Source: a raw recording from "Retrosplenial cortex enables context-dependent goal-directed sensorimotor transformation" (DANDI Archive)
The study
Thirsty head-fixed mice lick for water within 1 s of a 3 ms single-whisker deflection, rewarded in only one of two background noises (alternating every 20 trials); licking after a tone is always rewarded. It asks how context changes the flow of cortical activity from sensation to movement.

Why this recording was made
One of many widefield sessions, not chosen for what it shows. Awake female C57BL/6 mouse, left dorsal cortex through cleared skull, jRGECO1a (brighter = more population calcium; line inferred). One dF/F panel: anterior right, lateral up, midline along bottom; top right corner is outside the brain and can flicker. Approximate positions (x from left, y from top, %): whisker S1 (36,42), whisker S2 (34,26), auditory (26,18), tongue/jaw S1 (61,41), tongue/jaw M1 (74,52), anterolateral motor (80,66), whisker M1/M2 (70,81), retrosplenial (43,90). Brown noise (whisker rewarded). Whisker deflections 2.9 s (first lick ~3.4 s, water) and 12.5 s (first lick ~13.3 s, water); no-stimulus trial 25.1 s, no lick response; other movements unlisted. 200 frames, 0.15 s each (15 raw frames averaged), 0-29.85 s; 27.8 µm pixels, enlarged 2x. Each pixel's 25th percentile subtracted; black -2.6%, white +8.1%; smoothed; no haemodynamic, motion or bleaching correction, so blood volume also alters brightness; single cells unresolved.

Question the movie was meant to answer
Does cortical brightness change around the whisker deflections, licks and no-stimulus trial, and if so where and when?

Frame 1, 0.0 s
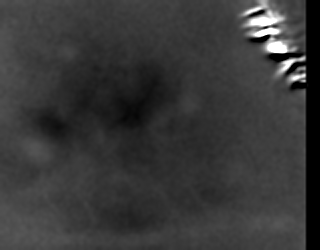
Neurons across one hemisphere's dorsal cortex, probably mostly excitatory pyramidal cells as in published Thy1-jRGECO1a mice [PMC6181368], are being read out as pooled activity: jRGECO1a brightens when calcium enters spiking cells, so each patch sums many cell bodies, dendrites and axons. In the mouse, a whisker deflection normally travels through brainstem and thalamus to whisker S1 and S2 within tens of milliseconds. From there, long-range axons reach whisker motor and frontal areas, and anterolateral motor cortex is known from other work to help plan and drive licking. Tongue and jaw areas then carry both motor commands and sensation from the moving mouth. In this brown-noise block a deflection predicts water, so the experiment asks how context gates the passage from touch to lick.

At this moment, about 3 s before the first deflection, the cortex is in a low-activity state. No area forms a bright focus, and most of the sheet lies near its own 25th-percentile baseline. Somatosensory cortex, around and just anterior to whisker S1, dips below it, as do a small posterolateral patch, probably visual cortex, and, faintly, retrosplenial cortex. These neurons are probably firing less than usual, as in a quiet, still animal, though greater blood volume absorbing light could also darken them. One frame cannot separate the two.

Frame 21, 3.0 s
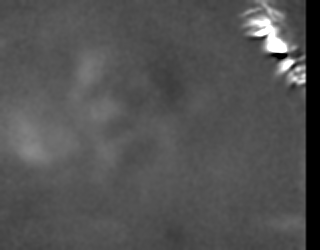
Whisker cortex probably responds to the touch: about 0.1-0.25 s after the deflection, neurons at whisker S1 and in a second patch close to the whisker S2 marker are brighter than just before it, the pair expected from thalamic input (in trained mice, a deflection evokes focal whisker S1 and S2 responses [PMC8285666]). The S2 patch stands out more from its surroundings than at any earlier moment, but the whisker S1 rise is faint and within its earlier spontaneous range, so one trial cannot establish it. The reflections beyond the brain edge also begin to shift, so a movement may be starting too. Tongue/jaw and anterolateral motor areas form no focus yet, about 0.4 s before the first lick.

The quiet state at the start did not last. By 1.1 s, without a listed stimulus, activity rose in posterolateral, probably visual, cortex and in cortex medial and anterior to whisker S1, probably limb and trunk regions, while the reflections shifted, so an unlisted movement is likely. Posterior cortex then switched off and on: it fell below the display floor at 2.0 s and again at 2.3 s, was bright at 2.4 s, dimmed once more at 2.6-2.7 s and was bright by 3.0 s. Synchronised pauses in firing could alternate this quickly; blood volume alone could not. The reflections stay steady, which argues against motion.

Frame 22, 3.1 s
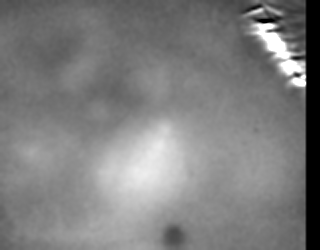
Neurons in limb and trunk somatosensory cortex, probably with adjacent limb motor cortex, switch on together within one frame, about 0.25 s after the deflection and before the first lick at about 3.4 s. The active zone lies medial and anterior to whisker S1, tapers toward tongue/jaw S1, and had no clear precursor at 3.0 s. Its site suggests a body movement, such as a postural shift or a paw movement preparing to lick, which drives these cells through motor commands and sensory feedback. The reflections began to shift at 3.0 s and shift further now, which fits. In trained mice, limb and trunk cortex also becomes active between touch and lick, largely with preparatory movements [PMC8285666]. Touch may have triggered the movement, but a coincidence is possible, since the same region rose at 1.1 s without a listed stimulus.

Whisker S1 does not develop into a strong focus, while the patch near S2 is still visible at about half its earlier contrast, so any touch response was weak and brief. The whole sheet also brightened, anterolateral motor cortex only slightly above its surroundings. This could be rising arousal or brain motion; added blood would usually darken the signal.

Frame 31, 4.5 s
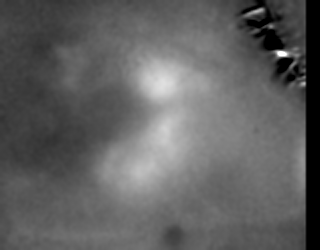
Mouth and face somatosensory cortex joins the limb activity as the mouse starts licking. A separate focus, just posterior and lateral to the tongue/jaw S1 marker, appears at 3.3 s, around the first lick at about 3.4 s, and is still strong at 4.5 s. Its neurons probably receive touch and proprioceptive input from the moving mouth and the water, but 0.15 s averaging cannot separate feedback from movement onset. Frontal cortex from tongue/jaw M1 to anterolateral motor cortex also brightens broadly at 3.3-3.5 s, about 1.5% above whisker motor cortex, without a sharp focus. That place and time fit lick initiation, though an edge this broad could include motion.

Limb and trunk cortex dips at 3.6 s, surges to its widest at 3.9-4.1 s, when much of it exceeds the display range, then falls sharply by 4.5 s. That second surge suggests renewed body or paw movement during licking, while the mouth focus outlasts it. Whisker S1 and posterior cortex are darker by 4.5 s, from reduced firing or from blood volume rising after the activity. Vessel-like streaks along the midline warn that motion or blood also contributes.

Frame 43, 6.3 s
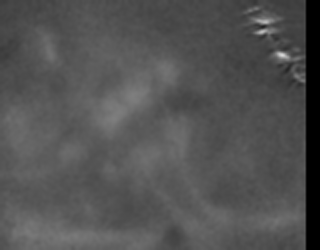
Cortical activity winds down after the rewarded lick, in separate bouts rather than one smooth decay. The mouth and face focus weakens by 4.8 s, partly recovers at 5.0 and 5.4 s and nearly disappears by 5.7 s, while a fainter patch beside it, nearer the tongue/jaw S1 marker, lasts until about 5.6 s. Renewed licking or swallowing could drive the rebounds, though later licks are not listed.

Limb cortex shrinks to a posteromedial focus, probably hindlimb, which strengthens at 5.4 s. Activity then appears more anteriorly and laterally, probably in forelimb cortex, dominating at 6.0 s before fading by 6.3 s. Different body parts probably moved in turn.

A compact face focus then lights at 6.15 s, between the old mouth focus and whisker S1, and by 6.3 s activity has spread from it into whisker S1, perhaps as facial movement passes into whisking. Tongue/jaw S1 dips at the same time, too fast for blood volume alone. Posterior, probably visual, cortex dips briefly and deeply at 4.7 s and again, in a smaller patch, at 5.4 s, probably brief pauses in firing. A branching vessel stands out at 5.1-6.0 s, so blood or motion contributes to the slower changes.

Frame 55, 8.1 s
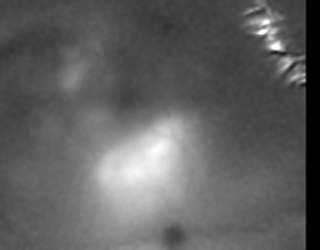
Limb and trunk somatosensory cortex, probably with adjacent limb motor cortex, fires strongly again by 8.1 s, with no listed stimulus. The zone resembles the one at 3.1 s and is absent at 7.8 s, when medial cortex is only diffusely brighter. A spontaneous body movement is the likeliest driver: the reflections beyond the brain edge, steady until 7.7 s, also shift at 7.8 s. So this zone can burst without touch.

Before that, tongue/jaw S1 darkens sharply at 6.6 s. The dark patch then shifts laterally and posteriorly, settling over the former mouth focus at 7.1-7.4 s and moving toward whisker S1 as it fades by 8.1 s. Neurons there may be falling silent in sequence after licking. Delayed blood inflow could contribute over the mouth area, but would not be expected to move. Posterior, probably visual, cortex joins the lull only briefly: a patch posterior to whisker S1 goes from bright at 6.5 s to deeply dark at 6.8 s and back by 6.9 s, and posterior cortex is then active until about 7.7 s while face cortex stays dark. The longer lull is therefore local to face cortex.

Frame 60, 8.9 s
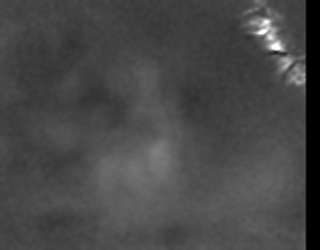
The limb and trunk burst ends within about 0.7 s, consistent with a single brief body movement rather than sustained activity. The zone is still near full strength at 8.2 s, then fades in place to a faint remnant by 8.9 s. jRGECO1a itself takes a few tenths of a second to dim after spiking stops, so most of the firing was probably over by about 8.3 s.

As it fades, the zone resolves into two foci from 8.4 s: a posterior one, probably hindlimb, and an anterior one, probably forelimb. The anterior focus outlasts the other at 8.7 s, so its neurons probably fired longer, as they did around 6.0 s.

A small patch near auditory cortex also fades by 8.6 s, while faint activity extends from the anterior focus toward the former mouth area. Whisker S1 stays dim. Slight brightness near anterolateral motor cortex at 8.9 s is too weak to interpret.

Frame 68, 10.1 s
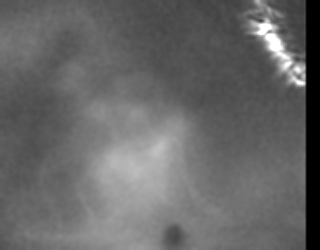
Limb and trunk somatosensory cortex, probably with adjacent limb motor cortex, fires in another strong burst with no listed stimulus. The order resembles that before 8.1 s: the reflections beyond the brain edge shift by 9.9 s as medial cortex, including retrosplenial, brightens diffusely, then the limb zone surges within one frame. The repeat supports spontaneous body movement as the driver, with motor commands and sensory feedback combined. Sharper vessels mean motion or blood probably adds to the sheet-wide brightening, but would not easily explain so focal a surge.

Whisker S1 neurons switch on first. After being darkest at 9.0-9.3 s, they form a focus by 9.75 s, one frame before the reflections shift and two before the limb surge, with no deflection. Whisking that begins ahead of the body movement could explain this. Earlier, a weak focus near tongue/jaw S1 peaks around 9.3 s and fades by 9.6 s, perhaps from a small mouth movement, while cortex posterior and lateral to the auditory marker brightens from 9.3 s, cause unknown.

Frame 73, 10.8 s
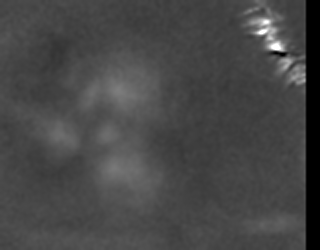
Limb cortex completes this burst in under a second, again as expected from one brief movement, but the order within it differs. The probable forelimb part is brightest at first, the probable hindlimb part catches up by 10.2 s, and by 10.5 s hindlimb neurons dominate before fading to a remnant at 10.8 s. In the 8.1 s burst the forelimb part lasted longer, so the body parts probably moved in a different sequence.

Face cortex follows. The former mouth area is active at 10.2-10.5 s, then activity shifts posteriorly, reaching cortex between whisker S1 and S2 by 10.8 s. With no deflection until 12.5 s, whisking or facial movement is the likeliest cause, though a spreading cortical wave could look similar. Small patches medial to whisker S1 and in posterior, probably visual or parietal, cortex also brighten. A patch posteromedial to auditory cortex comes and goes with the limb burst, role unknown.

The sheet-wide brightness fades while these foci continue, so motion or blood does not explain them easily.

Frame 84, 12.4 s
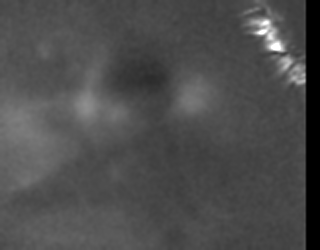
Whisker S1 neurons activate in the absence of a listed touch. As limb cortex falls quiet, a weak arc in whisker cortex at 11.1 s extends to tongue/jaw S1 at 11.3 s, then gives way to a compact focus at the whisker S1 marker at 11.4 s, which persists to 12.0 s and is almost gone by 12.2 s. Whisking is a likely driver, though spontaneous cortical activity would look similar. Face cortex just anterior and lateral darkens from 11.6 s, nearly recovers by 12.2 s and darkens again, too fast for blood volume alone, so its firing probably drops.

Posterior, probably visual, cortex brightens from 11.7 s and stays active, with a straight medial edge that suggests an areal border.

A new focus just posterior to whisker S1 is already visible at 12.3 s, before the 12.5 s deflection, so touch did not start it. It strengthens at 12.4 s, when tongue/jaw S1 also forms a focus well before the lick at about 13.3 s. The averaging window of this frame includes the deflection, so touch may add to the whisker focus, but the reflections also shift slightly. Mouth movement or spontaneous activity could explain the tongue/jaw focus.

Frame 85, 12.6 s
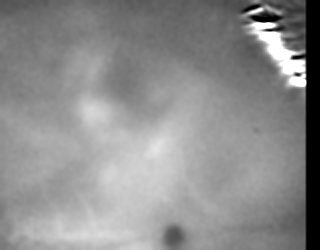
Whisker cortex probably responds to this touch too. The focus just posterior to the whisker S1 marker, present since 12.3 s, is now larger and somewhat stronger relative to its surroundings, and a second patch lights close to whisker S2, in the place that lit after the first deflection. Those are that patch's two strongest appearances so far, and unprompted limb bursts did not bring it out, which favours a small touch-evoked response over whisking alone. Because the S1 focus began before the touch, its size cannot be credited to touch alone.

Limb and trunk somatosensory cortex, probably with adjacent limb motor cortex, also switches on within one frame, about 0.1-0.2 s after the deflection and 0.7 s before the first lick, most sharply in its probable forelimb part. The touch may have triggered a body movement, since a limb burst has now followed both deflections. But unprompted bursts at 8.1 and 10.1 s looked similar, so coincidence remains possible.

The whole sheet brightens while the reflections shift strongly, so brain motion probably contributes alongside arousal. Tongue/jaw S1 no longer stands out. Frontal motor areas brighten diffusely without a focus, giving no clear sign of the coming lick.

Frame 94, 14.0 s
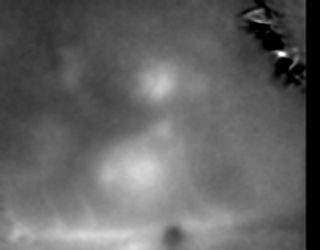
Mouth and face somatosensory cortex activates before the detected lick. The same focus that accompanied the first lick is back at 12.75 s, about 0.5 s ahead of contact at about 13.3 s, and lasts to 14.0 s. Water cannot have started it, so jaw or tongue movement before contact, or a preparatory signal, is more likely. Anterolateral motor cortex is also broadly brighter than nearby whisker motor cortex from 12.75 to 13.4 s, by about 0.5-1%, consistent with lick preparation and as around the first lick, though too diffuse to be sure.

Limb activity contracts to its probable hindlimb part, dips at 13.2 s, then surges and widens by 13.5 s, repeating the two-phase pattern around the first lick. A second movement as the mouse licks is the likely driver. The midline flares too, with vessel-like streaks, so blood or motion adds to that surge.

The whisker S1 focus is much weaker at 12.75 s and gone by 12.9 s, fitting a brief touch response or whisk. Cortex just posterior to it dips at 13.2 s, too briefly for blood volume alone.

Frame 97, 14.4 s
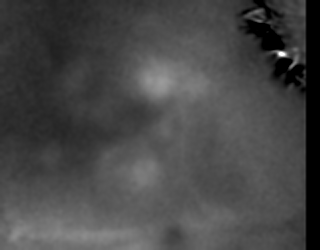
Limb and trunk cortex falls quiet ahead of mouth and face cortex, as it did after the first rewarded lick. The limb zone loses more than half of its brightness between 14.0 and 14.3 s, shrinking in place to a small core at its probable hindlimb part by 14.4 s. That speed is close to jRGECO1a's own decay (half-decay about 0.4 s in mouse cortex [PMC4846379]), so most limb firing had probably stopped by about 14.1 s, as the movement ended.

Mouth neurons stay active longer: their focus holds well until 14.3 s and dims clearly only at 14.4 s, about 1.1 s after first contact. Continued licking or swallowing could sustain them, though neither is listed. The patch beside it, nearer tongue/jaw S1, barely dims and so stands out more, much as it outlasted the main focus after the first lick.

Whisker and posterior cortex darken as the whole sheet and midline dim. Reduced firing or arousal, settling motion and delayed blood inflow could all contribute.

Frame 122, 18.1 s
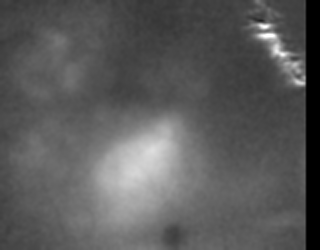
Limb and trunk somatosensory cortex, probably with adjacent limb motor cortex, fires another strong burst by 18.1 s, with no listed stimulus. The reflections, nearly steady from 15.0 to 17.9 s, shift with it, again favouring spontaneous body movement. The midline streak, present since the lick, vanishes with this shift, so it probably reflected brain position more than retrosplenial firing.

Mouth neurons wind down in bouts, as after the first reward: their focus weakens by 15.0 s and recovers at 15.2-15.6 s, perhaps with renewed licking or swallowing. From 15.8 s activity drifts posteriorly out of the mouth area and reaches whisker S1 by 16.5 s, without touch; facial movement passing into whisking, or a spreading wave, could do this. Whisker S1 goes dark at 17.1 s and is active again, with tongue/jaw S1, at 17.3 s, followed by a band medial to whisker S1 at 17.4-17.6 s.

Posterior, probably visual, cortex darkens from 14.6 s, reaches the display floor by 15.0 s, recovers by 15.6 s and is active at 16.2 and 17.6 s. The dark patch stays within the cortex while the reflections are nearly steady, so a pause in firing is likelier than motion or shadowing.

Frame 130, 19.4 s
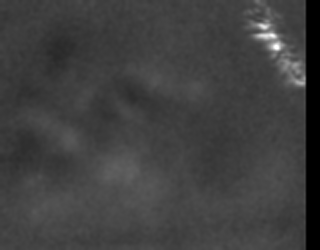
Limb and trunk neurons keep firing longer in this unprompted burst, staying strong from 18.1 to 18.9 s and then dropping to a faint, probably hindlimb, remnant by 19.4 s. The reflections beyond the brain edge keep shifting during this time, which supports a longer or repeated body movement. The balance within the zone changes too: its anterior, probably forelimb, part stands out at 18.1 s, its middle and posterior part at 18.3 s, and the anterior arm strengthens again by 18.6-18.8 s. Different limbs may be taking turns. The final drop is close to jRGECO1a's own decay, so most firing probably ended around 18.9 s.

The sheet-wide brightening is largely over by 18.3 s, so arousal or motion across the whole cortex does not explain the lasting focus. The patch posteromedial to auditory cortex again accompanies the burst, and mouth and face cortex is weakly active beside it. Whisker S1 forms no focus, arguing against strong whisker input.

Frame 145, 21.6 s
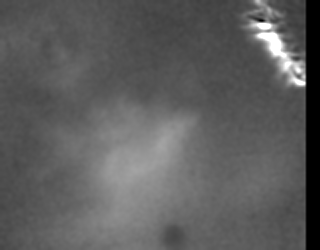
Limb and trunk somatosensory cortex, probably with adjacent limb motor cortex, bursts again by 21.6 s with no listed stimulus. It was dark at 21.3 s, and the reflections start to shift at 21.5 s, just before it, again favouring spontaneous body movement. A weaker medial rise at 20.3-20.4 s, also with shifting reflections, was probably a smaller movement.

Between limb bursts, sensory areas take turns. Tongue/jaw S1 is active at 19.7-20.1 s, perhaps from a small mouth movement. At 20.4 s a compact focus appears medial to whisker S1; by 20.9 s whisker S1 itself is active, followed by an arc from there toward tongue/jaw S1 at 21.2-21.3 s. With no touch listed, whisking or spontaneous activity could drive this. Cortex near and posterior to auditory peaks around 20.9 s, while a patch of probable visual or parietal cortex goes from dark at 20.7-20.9 s to active by 21.3 s.

The dark spot on the midline reappears at 19.8-20.1 s with nearly steady reflections: it is a place that brightens far less than its surroundings, so it says nothing about movement.

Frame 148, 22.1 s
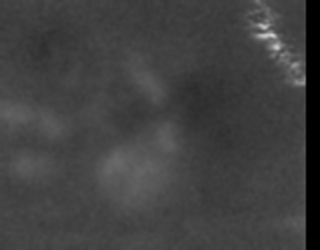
Limb and trunk cortex, probably with adjacent limb motor cortex, completes this burst in about half a second, as expected from another brief body movement. Activity resolves into probable hindlimb and forelimb foci by 21.8 s, and both fade in place to faint remnants at 22.1 s. The reflections settle at the same time, supporting a movement that is ending. The whole sheet dims too, so falling arousal, or settling brain motion, probably adds to the drop.

Face and whisker cortex change in a different pattern. A focus at whisker S1 at 21.8 s gives way at 21.9 s to an arc running laterally from the forelimb area. By 22.1 s a narrow strip remains in face cortex, between S2 and tongue/jaw S1. Whisking followed by facial movement could explain this, as could a spreading cortical wave. Tongue/jaw S1 darkens steadily from 21.8 s, too locally for the general dimming alone, so its neurons may be falling silent. Small posterior, probably visual, patches stay active.

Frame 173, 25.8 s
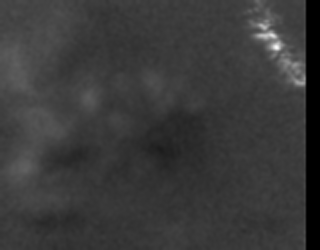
Posterior, probably visual, cortex switches off and on several times, with medial, partly retrosplenial, cortex dipping alongside. It falls below the display floor at 22.35 s, half recovers, falls again at 22.65 s and is bright at 22.8 s; further deep drops come at 24.3, 24.6 and 24.9 s, so successive drops lie about 0.3 s apart. Smaller dark islands lie wholly inside cortex, as at 23.1-23.3 s, and the reflections stay steady at 22.4-22.7 and 24.9 s, arguing against motion or shadowing. Synchronised pauses, perhaps a slow rhythm like the 5-Hz bouts known in mouse visual and retrosplenial cortex [PMC12894671], would fit, though 0.15 s frames cannot measure it.

Whisker S1 is active at 22.8-23.6 s without touch, joined by tongue/jaw S1 at 23.4-23.7 s. Around the no-stimulus trial at 25.1 s, activity extends from whisker S1 into posterior cortex, with a small focus near tongue/jaw S1. Such activity therefore needs no deflection or lick response. The patch near S2 that lit after both deflections stays dark, however, as a touch response should. A small, probably hindlimb, focus at 24.9-25.1 s precedes the trial, but no limb burst follows by 25.8 s, and anterolateral motor cortex stays unremarkable, consistent with no licking.

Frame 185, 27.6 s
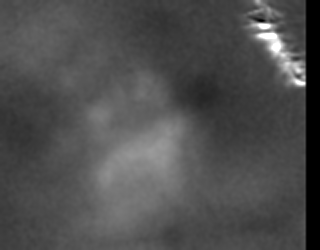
Limb and trunk somatosensory cortex, probably with adjacent limb motor cortex, bursts again by 27.6 s, 2.5 s after the no-stimulus trial and without a listed cause. It was dark at 27.3 s, and the reflections shift with it, again favouring spontaneous body movement. Another unprompted burst makes coincidence more plausible for those after the deflections. Tongue/jaw S1 stays dark beside it.

Before that, neurons just posterior to the auditory marker form a focus by 26.4 s that grows until 27.0-27.3 s, while the reflections stay steady, so motion does not explain it. An unlisted sound or spontaneous activity could drive it. It collapses as the limb burst begins; movement suppresses auditory cortex in other work, but one coincidence cannot show that here.

Whisker S1 and tongue/jaw S1 are active together at 27.0 s, with whisker motor cortex faintly brighter, perhaps during whisking and a mouth movement. A posteromedial patch, probably medial visual or retrosplenial, briefly darkens at 26.7 s, probably another pause in firing.

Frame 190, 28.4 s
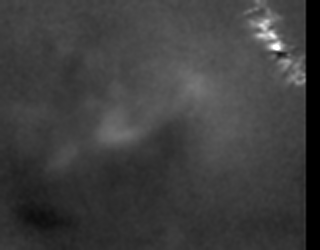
Limb cortex, probably sensory and motor, finishes this burst in about half a second. A probable hindlimb focus outlasts the rest until 27.9 s, and the reflections settle then too, as expected when a brief movement ends.

Face cortex follows, as after the 10.1 s burst. The former mouth focus strengthens at 27.8-27.9 s without a listed lick, so an unlisted mouth or facial movement probably drives it; this focus alone is not evidence of licking. By 28.4 s activity has moved to whisker S1 and its medial edge, and to tongue/jaw S1, dark until 27.9 s. A faint band links them along the now-quiet limb area. Whisking with jaw movement could explain this, as could a spreading cortical wave. Tongue/jaw M1 brightens diffusely.

Auditory-adjacent neurons fall below their surroundings at 27.9 s. A posteromedial patch, probably visual or retrosplenial, darkens abruptly at 28.4 s with steady reflections, suggesting another synchronised pause in firing.

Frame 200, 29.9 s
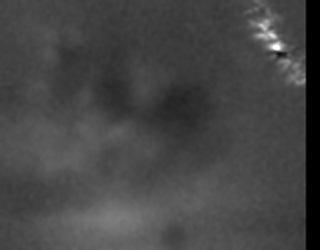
Sensory cortex quiets as retrosplenial cortex becomes active, with no stimulus listed. At 28.8-29.0 s, whisker S1 and a face focus beside tongue/jaw S1 are active together while frontal cortex from tongue/jaw M1 toward whisker M1/M2 brightens diffusely, probably during whisking with facial movement. By 29.4 s the strongest remaining compact focus lies between whisker and tongue/jaw S1, and by 29.9 s it is nearly gone.

Tongue/jaw S1 darkens from a small spot at 29.1 s to a broad patch by 29.9 s. Its neurons may be falling silent, but this slower dimming also fits delayed blood inflow.

Posterior, probably visual, cortex is broadly active at 29.1-29.4 s, then fades as a posteromedial patch briefly darkens. Retrosplenial neurons brighten by 29.9 s with steady reflections, so movement of the brain is an unlikely cause; internally generated activity is possible. Limb cortex does not burst before the recording ends.

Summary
Touch normally reaches whisker S1 and S2 through brainstem and thalamus, then frontal areas that help drive licking; jRGECO1a reports the pooled calcium of these neurons. Here the cortex moves from quiet (0.0 s) into brief regional bouts, dominated by limb and trunk somatosensory cortex, probably with adjacent motor cortex. These neurons switch on after both deflections (3.1, 12.6 s) and surge again around licking (3.9-4.1, 13.5 s). They also burst without a listed stimulus at 8.1, 10.1, 18.1, 21.6 and 27.6 s. Shifting reflections suggest spontaneous body movement, whose motor commands and sensory feedback could drive them.

Mouth and face cortex is active around both licks (3.3-4.5, 12.75-14.4 s), outlasts the limb surge and winds down in bouts. Whisker S1 activates intermittently, often without touch, while a patch near whisker S2 stands out most after the two deflections. Posterior, probably visual, cortex alternates quickly between activity and lulls. Limb cortex is quiet at 29.9 s, when retrosplenial neurons are active.

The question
This movie answers it partly. Brightness clearly changes around both deflections, mainly in limb cortex (3.1, 12.6 s), but similar unprompted bursts (8.1, 21.6 s) mean touch need not be the cause. A small touch response is likely in whisker cortex: a patch near S2 reaches its two strongest contrasts of the recording at 3.0 and 12.6 s, and does not appear around the no-stimulus trial. Whisker S1 itself is less decisive, faint at 3.0 s and, at 12.6 s, growing in a focus that began at 12.3 s, before the touch. Mouth cortex changes around licks, and on the second trial about 0.5 s before detected contact. Anterolateral motor cortex brightens broadly, without a focus, from 3.3 and 12.75 s. Around the no-stimulus trial, whisker and posterior cortex is active (25.2 s) but no limb burst follows by 25.8 s. Two rewarded trials, without motion or blood correction, cannot establish causes or test context.

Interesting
1. Probable hindlimb and forelimb neurons change order between bursts: forelimb activity lasts longer after 8.1 s, hindlimb after 10.1 and 27.6 s. Different movement sequences could explain this. The order is fairly clear, the cause uncertain. Paw video with limb-area mapping would test it.

2. Posterior cortex darkens deeply and briefly, often twice or more about 0.3 s apart (2.0 and 2.3; 22.35 and 22.65; 24.3, 24.6 and 24.9 s). Synchronised pauses in firing, perhaps a slow rhythm like the 5-Hz bouts of mouse visual cortex [PMC12894671], could explain it. Confidence is moderate: a calcium-insensitive control mouse shows no such fast swings, but the drops are steeper than jRGECO1a's half-decay of about 0.4 s [PMC4846379] easily allows. Electrode recording and the unaveraged 100 Hz frames would test it.

3. Neurons posterior to auditory cortex build up activity from 26.4 to 27.3 s, then quiet as the limb burst begins. Movement may suppress them, as locomotion does auditory cortex on average [PMC10499203], but this is one coincidence, and a patch near auditory cortex accompanies other bursts, so confidence is low. Aligning many sessions to video-detected movement, with sound monitored and auditory cortex mapped, would test it.

